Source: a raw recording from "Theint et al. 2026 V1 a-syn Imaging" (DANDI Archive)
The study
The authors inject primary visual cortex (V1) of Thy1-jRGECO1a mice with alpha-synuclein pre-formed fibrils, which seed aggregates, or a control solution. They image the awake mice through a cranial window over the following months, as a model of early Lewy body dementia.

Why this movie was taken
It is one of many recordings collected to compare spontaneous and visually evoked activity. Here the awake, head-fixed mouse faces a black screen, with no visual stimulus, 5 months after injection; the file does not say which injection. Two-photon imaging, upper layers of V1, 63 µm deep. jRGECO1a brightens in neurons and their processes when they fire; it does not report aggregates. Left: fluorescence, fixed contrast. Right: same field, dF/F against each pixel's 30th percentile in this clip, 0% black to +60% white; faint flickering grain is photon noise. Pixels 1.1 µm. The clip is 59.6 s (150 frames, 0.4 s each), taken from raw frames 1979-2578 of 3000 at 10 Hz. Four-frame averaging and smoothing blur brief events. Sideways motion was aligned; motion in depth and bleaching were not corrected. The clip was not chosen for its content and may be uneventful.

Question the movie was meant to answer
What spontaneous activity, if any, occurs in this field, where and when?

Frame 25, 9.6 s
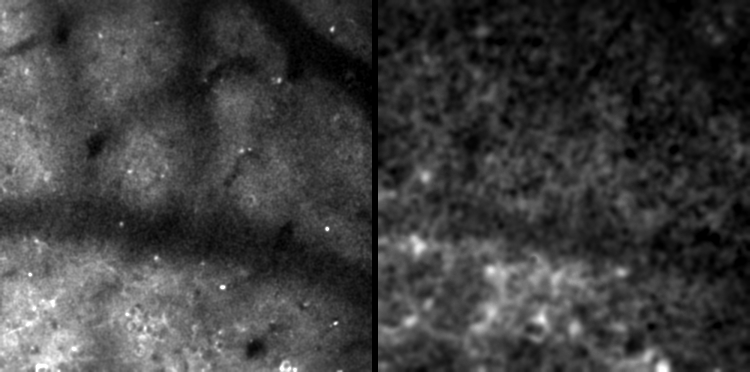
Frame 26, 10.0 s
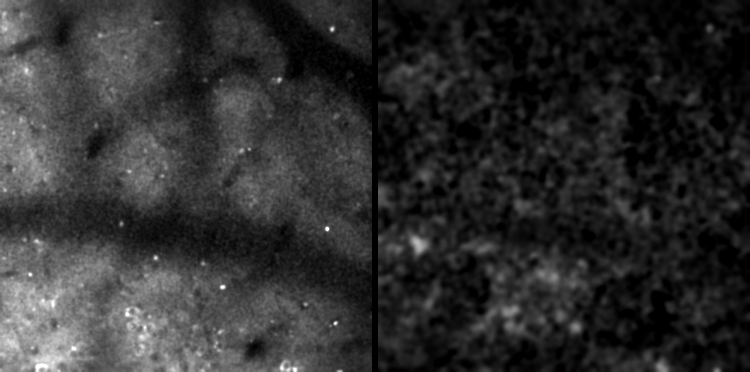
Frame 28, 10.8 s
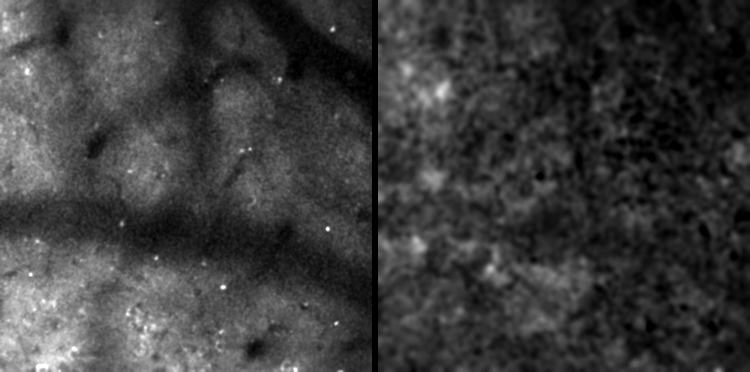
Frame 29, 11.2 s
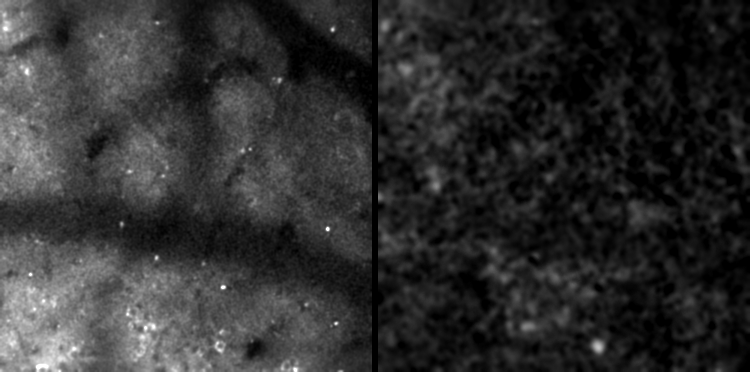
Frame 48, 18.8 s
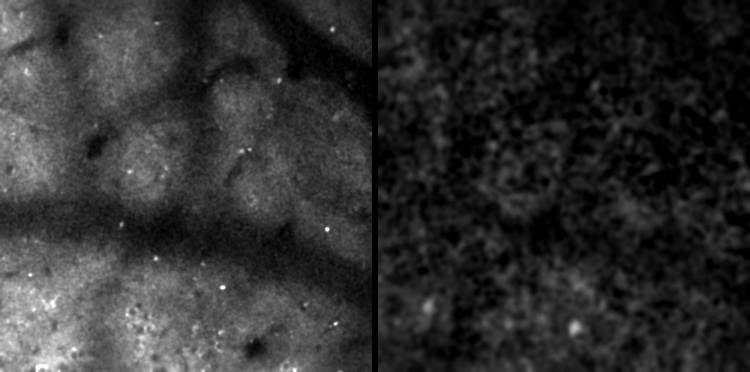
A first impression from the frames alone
One ring-shaped body fires mainly when the surrounding neuropil is quiet or falling. Seen: this site brightens at 8.8, 11.6, 32.4, 42.0-42.4 and 52.4 s, by about 25-50%. Each time the shared haze is near baseline, decaying or at a low, and the site is not conspicuous at the 9.6 or 43.2 s rises. The last three events are roughly 10 s apart. Inference: a cell or compartment could be active in the opposite state to most of the tuft and axon signal, for example when arousal drops. Five events are few, and dark surroundings make spots easier to notice.

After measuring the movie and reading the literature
One ring-shaped body fires mostly between haze rises
A small ring-shaped structure in the visual cortex of one awake mouse, probably a nerve cell body, lit up five times in a minute; at four of the five peaks the background glow was low, but without background subtraction it is simply unrelated to that glow, so there is no proof that it avoids the network's activity.

The decisive test, the unsubtracted trace over the whole 3000-frame recording with pupil or running, could not be made. In the one minute available, the unsubtracted ring is unrelated to the haze (r=+0.09, p=0.77), and turns negative only as surround is subtracted, reaching -0.30 at full subtraction. 'Opposed to the network' is therefore not shown.

What is seen is a single ring, about 16 x 10 µm with a dim core, in superficial V1 of one awake mouse. All five named events are real: 20-45% raw rises, 5-9 robust SDs above the surround at their peaks, unsaturated and without a change in image structure. A cell body with dim nucleus is the natural reading, inferred from shape; this line labels mainly pyramidal neurons.

Four of five peaks fall in the lowest third of the haze and the fifth at the 43rd percentile; but one of five begins at the 89th percentile, so 'each time' is wrong. The ring is silent at the two largest rises. Circular shifts give p=0.027 for the five peaks, 0.04 with two weaker events added, and 0.17 if every prominent raw peak is counted. Dropping single events moves the first value between 0.027 and 0.073. Among 54 active sites, the ring is second lowest in correlation; site-wide p is 0.02 for the subtracted correlation and 0.44 for the event-based measure. Two of five other movies hold sites as negative after subtraction, and none passes the event-based test.

Could processing make it? The transients, no. Their apparent opposition, partly: surround subtraction creates the negative correlation. Dark surroundings did not help detection of injected pulses. Averaging four frames blurs timing to 0.4 s, which matters for the event that starts on a haze rise. The excerpt is one minute of five, so the timing relation may be chance. The haze is as strong, relatively, over the large dark vessel as in tissue, so it is partly scattered or out-of-focus light and not a pure local neuropil signal.

The ring's partner 46 µm away co-fires (r=0.62). Whether it belongs to the same cell is untested, and it is not independent support.

I favour weak coupling to the population (about 75%) over true opposition (about 12%). Nearest known, of papers opened, is PMC11136495, where some cortical neurons are active at low arousal or negatively correlated with walking. What remains new is one instance without behavioural data. The source paper could not be opened.

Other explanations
1. A cell truly opposed to the haze (low arousal or offset active): about 12%. For: 4 of 5 peaks low, p=0.027 (0.04 with the two weak events); excess correlation site-wide p=0.02; equal detection at high and low haze. Against: raw r=+0.09, p=0.77; event-level site-wide p=0.44; onset of 1 of 5 and one weak event at the 89th-90th percentile; leave-one-out up to 0.073 (peaks) or 0.22 (onsets); no behaviour.
2. Analysis artefact as the whole account of the apparent opposition (over-subtraction, or display on a dark surround): about 8%. For: the negative correlation scales with the subtraction coefficient. Against: the event-timing tests use haze alone, and injection shows no visibility bias.
3. Depth motion: about 2%. Structure correlation normal at events; small axial shifts not excluded.
4. Haze partly not neural (laser, detector, scattered or out-of-focus light): about 3% as the whole account. For: relative haze gain over the dark large vessel (1.12-1.13) is as high as in tissue (0.97-1.2), so the haze is not purely local neuropil. Against: gain is only 0.43 over the pial vessel and 0.35-0.83 in unsaturated bright dots, not the uniform 1 of a gain change. If true, 'opposite to neuropil' would have no meaning.
5. Pathology-specific cell: untestable; injection unknown and channel blind to aggregates.

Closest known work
Nearest: PMC11136495 (opened, passages): awake-mouse two-photon mesoscope; some neuron clusters active in low arousal, some neurons negatively correlated with walking. Same: single cells active opposite to the majority. Differs: behaviour measured, large populations, no haze reference. Left as new: only that one superficial ring and a partner spot in this mouse fired five times, four peaks in low haze.
PMC9512619 (opened): 21.3% of visual-cortex neurons depressed after fidgets; behaviour-aligned.
PMC5946730 (opened): 35% of V1 pyramidal cells significantly positive or negative with running; superficial Pvalb cells more often negative.
PMC13171287 (opened): macaque V1/V4 soloists and choristers.
PMC5519560 (opened): V1 neuropil coherent over at least 200 um.
PMC6181368 (opened): Thy1-jRGECO1a mainly in glutamatergic pyramidal cells, GABAergic cells generally not accessible; argues against an interneuron.
PMC8643497 (opened): fibril-seeded cortex with increased spontaneous activity and synchrony.
PMC4449271: tried, not available.

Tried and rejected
Saturation: rejected. Easier detection in the dark: rejected by injection. Focus shift: no support. Laser or detector flicker as sole source of haze: not supported, though haze over the large vessel is as strong as in tissue. Negative correlation as a property of the ring: not robust, depends on subtraction. Fixed lag: weak positive correlation when haze leads by 2 s (r about 0.28), but time since the last haze peak ranges 0.4-5.2 s. 10 s rhythm: two intervals. Same-field replication: no match. Full 3000-frame test and behaviour: data not available.

